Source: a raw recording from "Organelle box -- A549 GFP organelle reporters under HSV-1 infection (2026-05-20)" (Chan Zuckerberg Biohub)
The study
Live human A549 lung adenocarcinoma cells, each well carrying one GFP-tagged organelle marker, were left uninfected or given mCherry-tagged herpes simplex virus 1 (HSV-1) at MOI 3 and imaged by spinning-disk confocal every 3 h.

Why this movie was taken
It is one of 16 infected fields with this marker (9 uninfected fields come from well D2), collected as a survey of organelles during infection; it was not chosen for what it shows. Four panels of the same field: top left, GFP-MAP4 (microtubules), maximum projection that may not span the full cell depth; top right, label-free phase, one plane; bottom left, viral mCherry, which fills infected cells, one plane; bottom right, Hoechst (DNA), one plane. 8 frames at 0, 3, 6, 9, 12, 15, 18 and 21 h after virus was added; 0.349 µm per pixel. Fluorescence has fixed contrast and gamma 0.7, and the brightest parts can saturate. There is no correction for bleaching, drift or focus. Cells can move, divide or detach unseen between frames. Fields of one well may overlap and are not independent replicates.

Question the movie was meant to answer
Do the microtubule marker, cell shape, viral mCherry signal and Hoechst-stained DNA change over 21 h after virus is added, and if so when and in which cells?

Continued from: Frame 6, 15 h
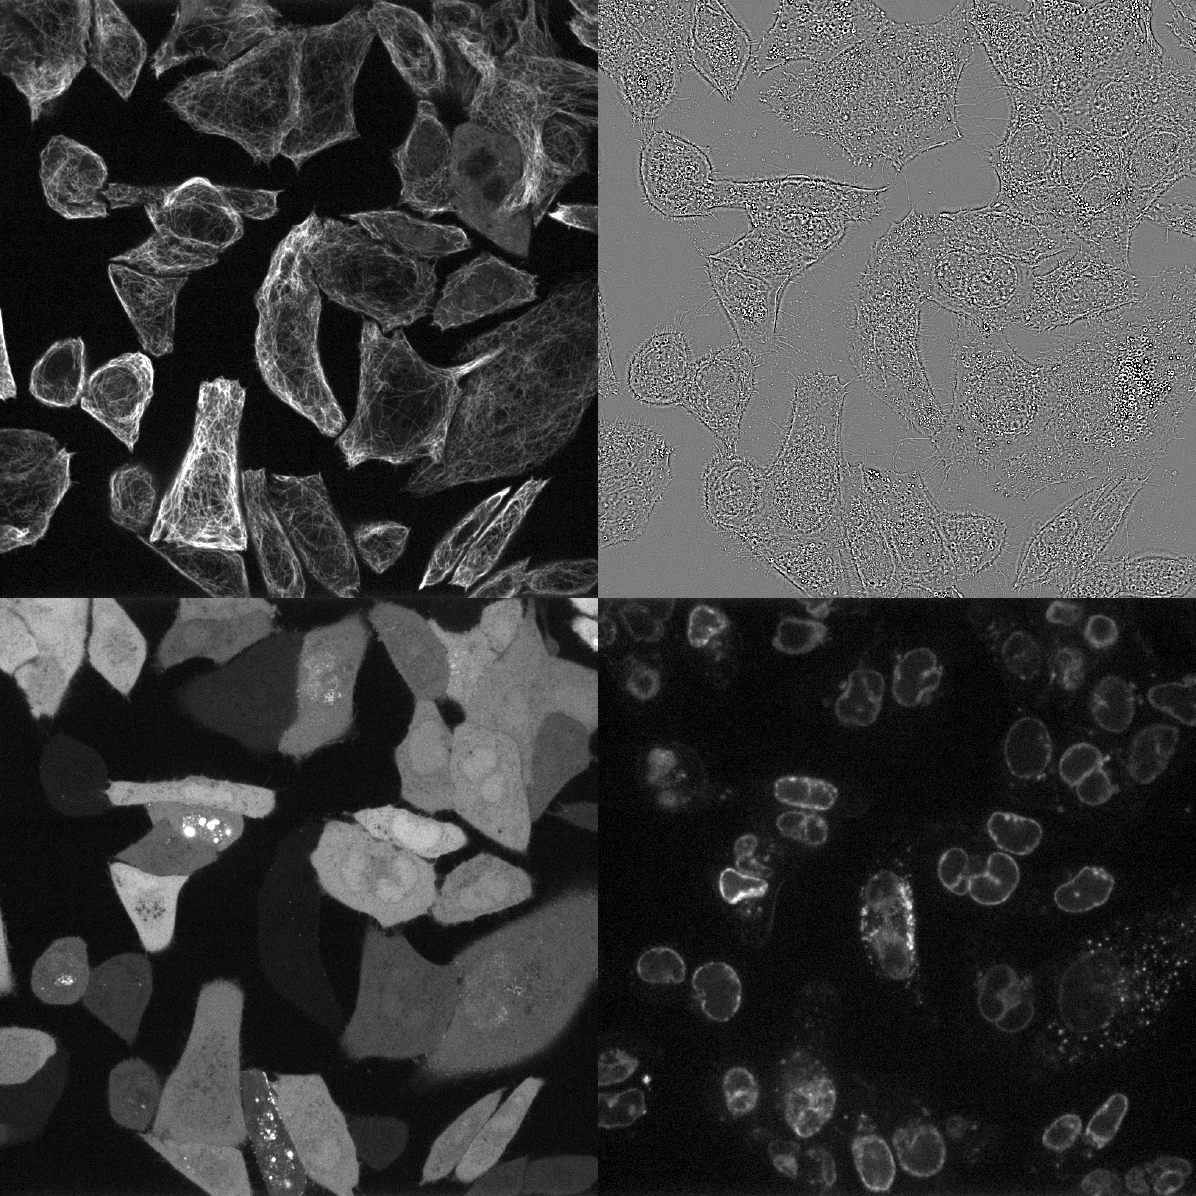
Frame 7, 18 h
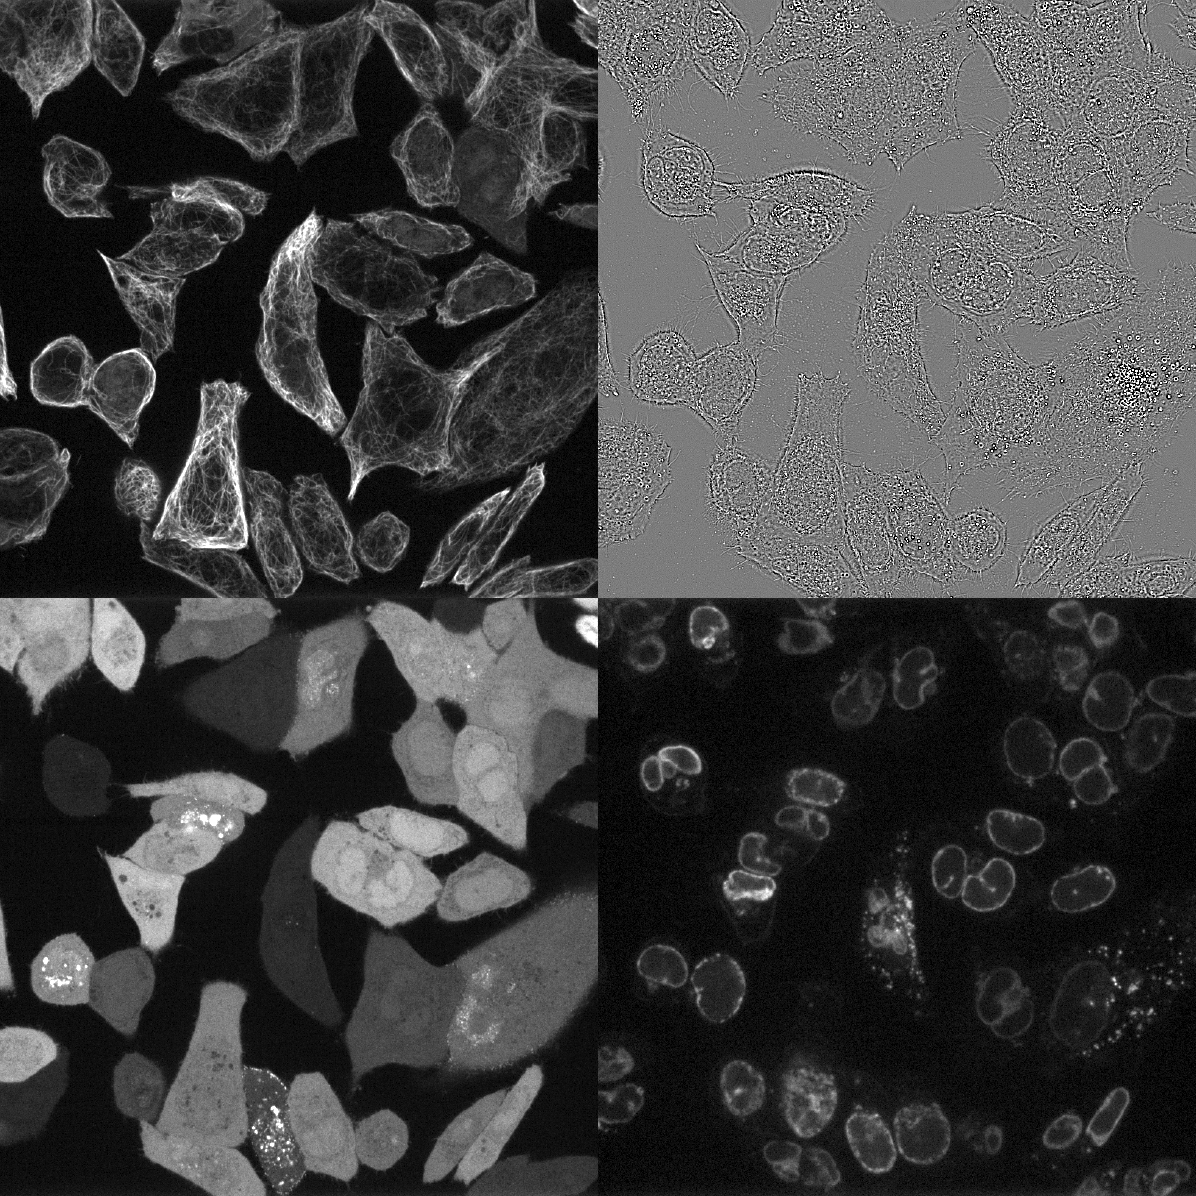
Infected cells are now mostly deepening their viral programme, with few new ones joining. The late starter beneath the cell with large mCherry puncta has risen sharply, as has the small lower cell, which was faint at 15 h and has rounded up again. The crescent cell has brightened but stays as weak as the triangular one. Its two smooth oval nuclei have nevertheless given way to a cluster of small, unevenly bright lobes, perhaps chromatin collapse or nuclear fragmentation, though a focus shift may contribute. In the broad central cell, both nuclear lobes now fill with mCherry inside sharp chromatin rims, consistent with reporter gathering where virus replicates.

mCherry puncta have multiplied in the left member of the left pair and around the nucleus of the largest cell, where they are largely separate from the Hoechst-channel puncta. They could be lysosomal reporter or viral assemblies.

Microtubules persist in most cells, but one mCherry-positive cell at the upper edge now has diffuse GFP around its dark nucleus with few filaments, suggesting a second, partial loss. The left pair keeps cortical rings, with hazier GFP inside the right member, perhaps partial disassembly or MAP4 release. The long cell above the wedge has drawn one end into a thin tail, and the small infected ball beside the bright GFP cell has compacted around dense, coiled filaments, so contraction does not require filament loss.

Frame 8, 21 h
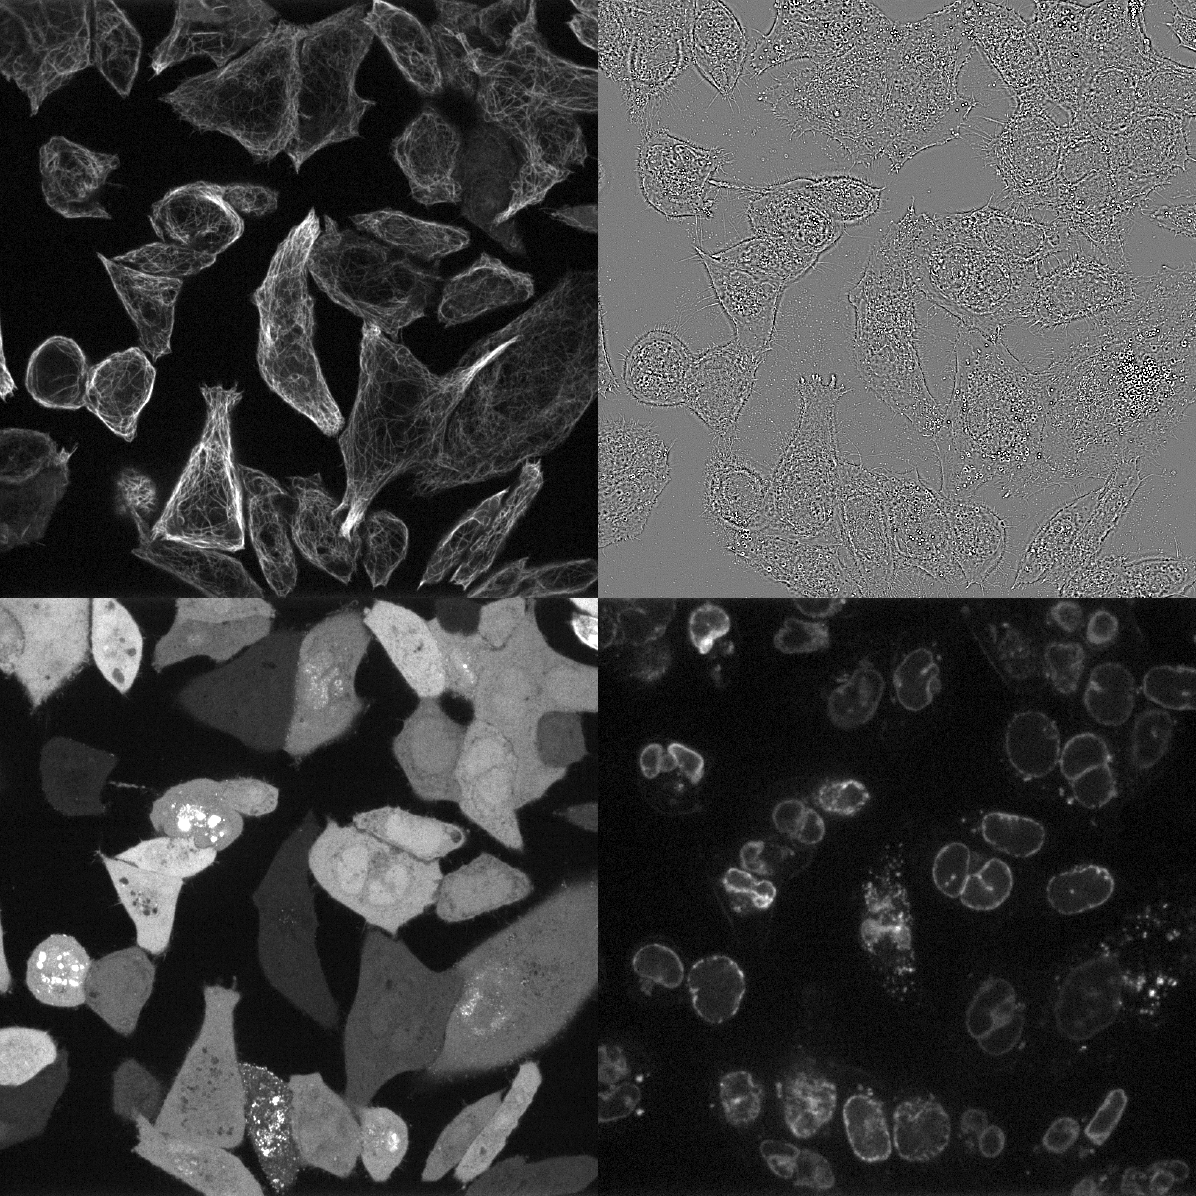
By 21 h, infection is no longer clearly recruiting cells; those already infected keep remodelling. The crescent and triangular cells stay weak. The small lower ball has respread into an angular cell as its mCherry rose sharply and formed bright puncta, again separating rounding from viral expression. mCherry-excluding vacuole-like spaces have become more prominent in the very bright GFP-MAP4 cell, perhaps swollen endosomes or lysosomes. Chromatin rims persist around nuclei that are mostly larger: the right member of the left pair has reached about 430 µm², from about 180 at 6 h, although the bright lower spindle pair shows little swelling.

The long cell above the wedge has withdrawn its tail, leaving a thin mCherry-positive strand, while its neighbour with large puncta has rounded up inside coiled microtubules. The broad lower cell now gathers microtubules into a thick bundle along its extended tail.

The left pair's left member keeps a cortical ring around an emptier interior, but its partner again shows clear filaments, so my 18 h suggestion of partial disassembly is weakened. A weakly mCherry-positive cell at the lower left edge now has hazy GFP with only a few short filaments. Its immediate neighbour's filaments remain sharp, so filament loss is more likely than a focus change. Overall, lattice rearrangement still outweighs wholesale loss, and I see no clear lysis.

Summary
HSV-1 depends on host transport and nuclear machinery: in other work, capsids ride microtubules to the nucleus, where viral DNA replicates. Here the A549 cells began as a connected sheet and had retracted by 3 h, when mCherry was barely detectable in a few cells. From 6 h, viral expression was obvious in a subset of cells. It had spread to most by 9 h and recruited late cells through 12–18 h, probably because virus dose, entry time and host state differed. Uneven onset is also reported at similar virus doses [PMC5671993]. Host chromatin moved to the nuclear rim from 6 h, most tracked infected nuclei then swelled about 1.5- to 2.4-fold in area by 21 h, and reporter accumulated in many nuclei from 9–15 h, consistent with replication compartments. Microtubules mostly survived, gathering into bundles, cortical rings and coils; one cell had become diffusely GFP-labelled by 9 h, and two others lost many filaments by 18–21 h. Rounding and blebbing were sometimes reversible, and no clear lysis appeared by 21 h.

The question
All four readouts changed. Cell shape changed first, across the field by 3 h. mCherry and chromatin rims appeared clearly in some cells at 6 h and spread by 9–12 h; the crescent and upper triangular cells remained weak at 21 h. Microtubules rearranged from 3 h, but clear filament loss remained exceptional, whereas HSV-1 ICP0 dismantles the network in Vero cells [PMC2882321]. Added GFP-MAP4 might stabilize it here. Three uninfected fields stayed spread, filled their gaps and showed mitoses in two fields, without chromatin rims or mCherry, while two other infected fields also broke up. These changes therefore go with the infected well, although an effect of the inoculum itself cannot be excluded. Within the field the link is looser: rounding tracked mCherry poorly, and blebbing also occurs without virus. Chromatin rims with nuclear swelling are the most infection-like change. Hoechst dimmed lastingly here but not in uninfected fields, so bleaching alone is unlikely; uninfected GFP is too affected by focus to judge the GFP decline. Frames at 0, 6, 12 and 21 h show the main sequence.

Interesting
1. Several strongly GFP-MAP4-positive cells, including the brightest and the crescent, gained mCherry late. Excess MAP4 might hinder motor-driven capsid transport. Confidence is very low: across 23 cells, GFP at 6 h and mCherry onset were only weakly related (rank correlation 0.25, not significant), and contraction and saturation distort that GFP. Test: compare initial GFP with onset across wells, then titrate MAP4 and track capsids.

2. Some cells had rimmed chromatin while mCherry was weak, including one of the 6 h spindle pair, and the rounded cell beside the long one still at 18–21 h. Slow fluorophore maturation cannot explain such lasting weakness, so reporter output probably differs from replication. Confidence is moderate that the signals differ, low on cause. Test: image ICP8 and newly made viral DNA alongside mCherry.

3. Bright mCherry puncta accumulated in a few cells, while mCherry-excluding vacuoles appeared in the brightest GFP cell and the wedge-shaped cell. These suggest different endolysosomal responses, though puncta could be viral assemblies. Confidence is high in the structures, low in identity. Test: label LAMP1, capsid and envelope proteins, and inhibit lysosomal acidification.

